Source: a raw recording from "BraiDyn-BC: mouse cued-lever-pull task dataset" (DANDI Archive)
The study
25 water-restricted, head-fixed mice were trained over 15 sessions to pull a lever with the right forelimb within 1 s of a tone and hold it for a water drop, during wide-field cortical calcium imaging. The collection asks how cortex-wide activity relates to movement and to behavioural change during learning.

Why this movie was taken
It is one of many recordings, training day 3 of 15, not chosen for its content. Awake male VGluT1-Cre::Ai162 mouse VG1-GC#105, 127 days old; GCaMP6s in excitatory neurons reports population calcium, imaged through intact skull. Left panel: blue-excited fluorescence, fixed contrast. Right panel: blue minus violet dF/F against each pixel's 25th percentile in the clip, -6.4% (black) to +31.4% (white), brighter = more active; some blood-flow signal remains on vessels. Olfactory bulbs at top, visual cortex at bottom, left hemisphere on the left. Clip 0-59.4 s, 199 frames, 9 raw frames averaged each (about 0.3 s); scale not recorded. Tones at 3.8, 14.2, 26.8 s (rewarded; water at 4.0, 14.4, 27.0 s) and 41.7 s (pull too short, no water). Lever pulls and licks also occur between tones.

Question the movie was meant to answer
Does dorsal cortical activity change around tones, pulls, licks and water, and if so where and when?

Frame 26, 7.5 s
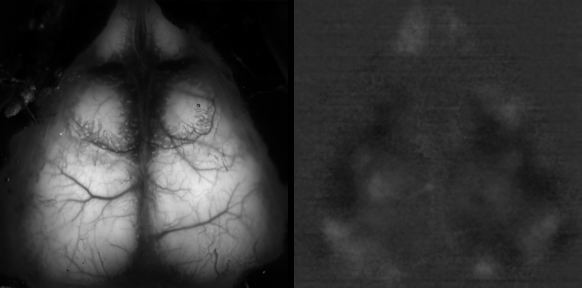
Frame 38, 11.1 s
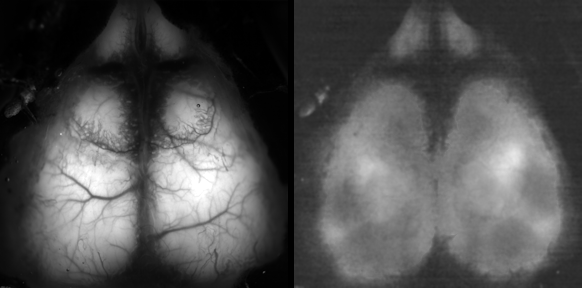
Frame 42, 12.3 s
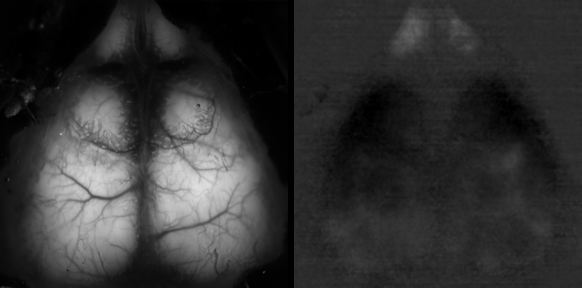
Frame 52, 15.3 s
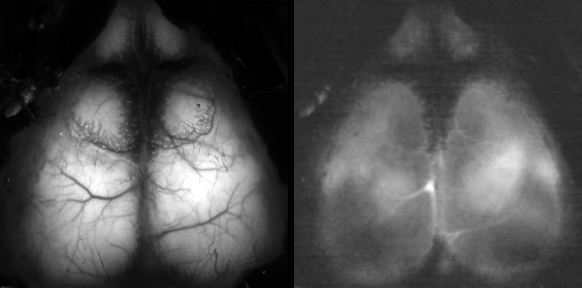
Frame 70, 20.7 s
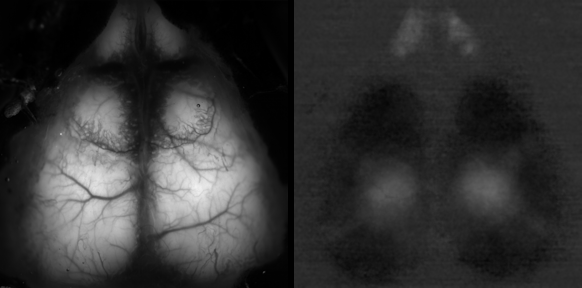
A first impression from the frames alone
Strong venous surges follow all three water deliveries but are absent after the unrewarded tone and in equally strong uncued bursts. Frames: sinus and tributary veins are the brightest structures at 4.8, 15.0-15.3 and 27.3 s, and still visible at 28.8 s, starting about 0.2-0.3 s after each water drop. No such signal appears at 42.0-42.3 s (unrewarded tone, with licking), at 11.1, 23.1, 38.1 or 49.8 s (strong uncued bursts), or during the long uncued pulls at 45.6 and 57.6 s. Pull length and cortical burst size therefore do not explain it. Exceptions: my notes record brief vein signal near the bursts of 7.8, 10.5 and 18.9 s, weaker than after water. The notes called it movement-related blood shift; its near-selectivity for water was not noticed. Inference: drinking, swallowing, jaw and neck effort or bracing may change venous pressure or displace the brain. If so, water leaves a distinct physiological mark even though the neuronal response looks similar, and it could contaminate reward-aligned maps. Only three rewards, all with longer licking.

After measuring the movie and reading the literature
Midline brain veins brighten with movement, not only water
The large veins along the middle of the brain brighten, probably because they briefly hold less blood, when these mice pull, lick or struggle; this happened in all 12 bouts with water but also in 29 of 44 bouts without, so water is not required, although water bouts, which were always longer, gave the larger average change.

What cannot be settled comes first: no unrewarded bout of 44 was as long as the shortest water bout of its clip, and water never came without movement. Whether drinking itself adds to the vein signal is therefore open.

What is seen: the sagittal sinus, a left parietal bridging vein and posterior branches brighten in the first frame after each of three water drops, reaching 7.7-8.8 points above their surround against a robust noise of 0.64, and stay bright for the bout. The rise is in the raw blue image, unsaturated, with in-plane shift no more than 0.04 px and a one-signed cross-vein profile. Axial motion was not measured. Averaging limits timing to about 0.3 s; percentile baselines enlarge the percentages of dark veins.

What does not hold: exclusivity. In the main clip 4 of 12 unrewarded bouts exceed 2 points, one reaching 5.2. In three further clips 25 of 32 do, and 6 of 32 match or exceed the smallest water peak. In mouse #116 the peak precedes the water, and both unrewarded tones give events. In the same mouse as the main clip, on day 4, 3-6 points appear during and after its largest movement with no licks or water in the clip. All 12 water bouts give events.

What survives of the first reading: water bouts average larger in every clip (1.5-5.5 times; stratified p = 0.0005 for the three others). They are also longer. The covariate regression (water t = 1.9 overall, 0.7 without the main clip) extrapolates and is not decisive.

Movement is the best common factor, not a complete one. Load sensor and vein correlate in six clips (rho 0.37-0.85), but only 0.35 (p = 0.095) in the main clip without water bins, and 15 of 44 unrewarded bouts, including two long pulls, give no event.

Cause: brightening implies less absorbing blood; the violet change implied by the panels also rises. This is inference, so 'surge' is likely the wrong direction. Pressure, constriction and muscle pumping are untested.

Known or new: early blood loss from these veins at running onset is published (PMC11931294), as is dural constriction (PMC4181491) and haemodynamic occlusion of fluorescence (PMC12119086). The passages of the dataset paper that I read do not report it. What is left is a pull-and-lick case in clips from three mice. Simple-subtraction maps near the midline may carry it; the authors' regression was not tested.

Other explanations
1. Water or swallowing as the only cause: <3%. Against: events in 29 of 44 unrewarded bouts and before water in #116.
2. Drinking adds to a movement effect: about 40%. For: larger mean after water in 4 of 4 clips, stratified p = 0.0005 in the three others; water term t = 1.9 with pull and lick duration as covariates. Against: that term is t = 0.7 without the main clip and negative in other2 and other3. Durations of water and other bouts do not overlap, so the regression is extrapolating and settles nothing.
3. Bout length or vigour alone accounts for the water excess: about 55%. Against: long pulls at 44.9 and 53 s give nothing.
4. In-plane shift or registration: about 3%. Axial brain motion was not measured; if it presses the sinus it belongs to the best explanation, but a pure focus change is not excluded, about 7%.
5. Cortical calcium glow: about 3%. The larger cortical burst at 41.9 s gives 1.4.
6. Oxygenation rather than volume: about 10%, not tested.

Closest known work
Nearest, opened: PMC11931294 (passages). Voluntary locomotion in awake mice gives a fast early fall in total haemoglobin in large veins draining to the sagittal sinus and in meningeal veins. Same: vessels, inferred sign, speed, movement trigger. Differs: running, HbT imaging; there the early fall does not depend on locomotion size, whereas here the size varies between bouts.
PMC4181491 (abstract, opened): most dural vessels constrict in running mice; pial vessels dilate. Two-photon diameters.
PMC12119086 (passages): activity-independent GFP brightens at locomotion onset through haemodynamic occlusion, sagittal sinus named for ACC; chewing and licking named as drivers of brain movement.
Left as new: the same kind of vein signal in a pull-and-lick task. Searches found nothing on reward or licking and the sinus, but they were few and limited to titles and abstracts.

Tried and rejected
- Water exclusivity: holds in this clip, fails in 3 of 3 others with water. My first draft said 'not drink' in its title and 'equally without water'; withdrawn, because the average after water is larger in all four clips.
- Fixed window: water/unrewarded ratio 5.5 main, 1.6, 1.6, 1.5 elsewhere.
- Length-matched comparison: impossible, 0 of 44 unrewarded bouts are as long (pull plus lick) as the shortest water bout of their clip.
- Events outside bouts: 5 of 57 local maxima above 2 points lie outside my bout list; all are near pulls or licks in the recorded events that I had left off it (other2 57.9 s; other3 33.5-33.8 and 57.2 s).
- Processing: 9-frame averaging limits timing to about 0.3 s but cannot create bright veins; they are also in the raw blue. The 25th-percentile baseline and dark vein pixels enlarge percentages; dim-pixel damping makes the implied violet figure approximate. One minute of a 30-minute session with 3 waters could have produced the apparent exclusivity by chance of excerpt.
- Masks in other2, other3 and other5 were chosen by positive skew, which favours finding peaks but not their timing; in other5 the mask took cortical edge, so its correlation is weak evidence.
- A check failed on an import.

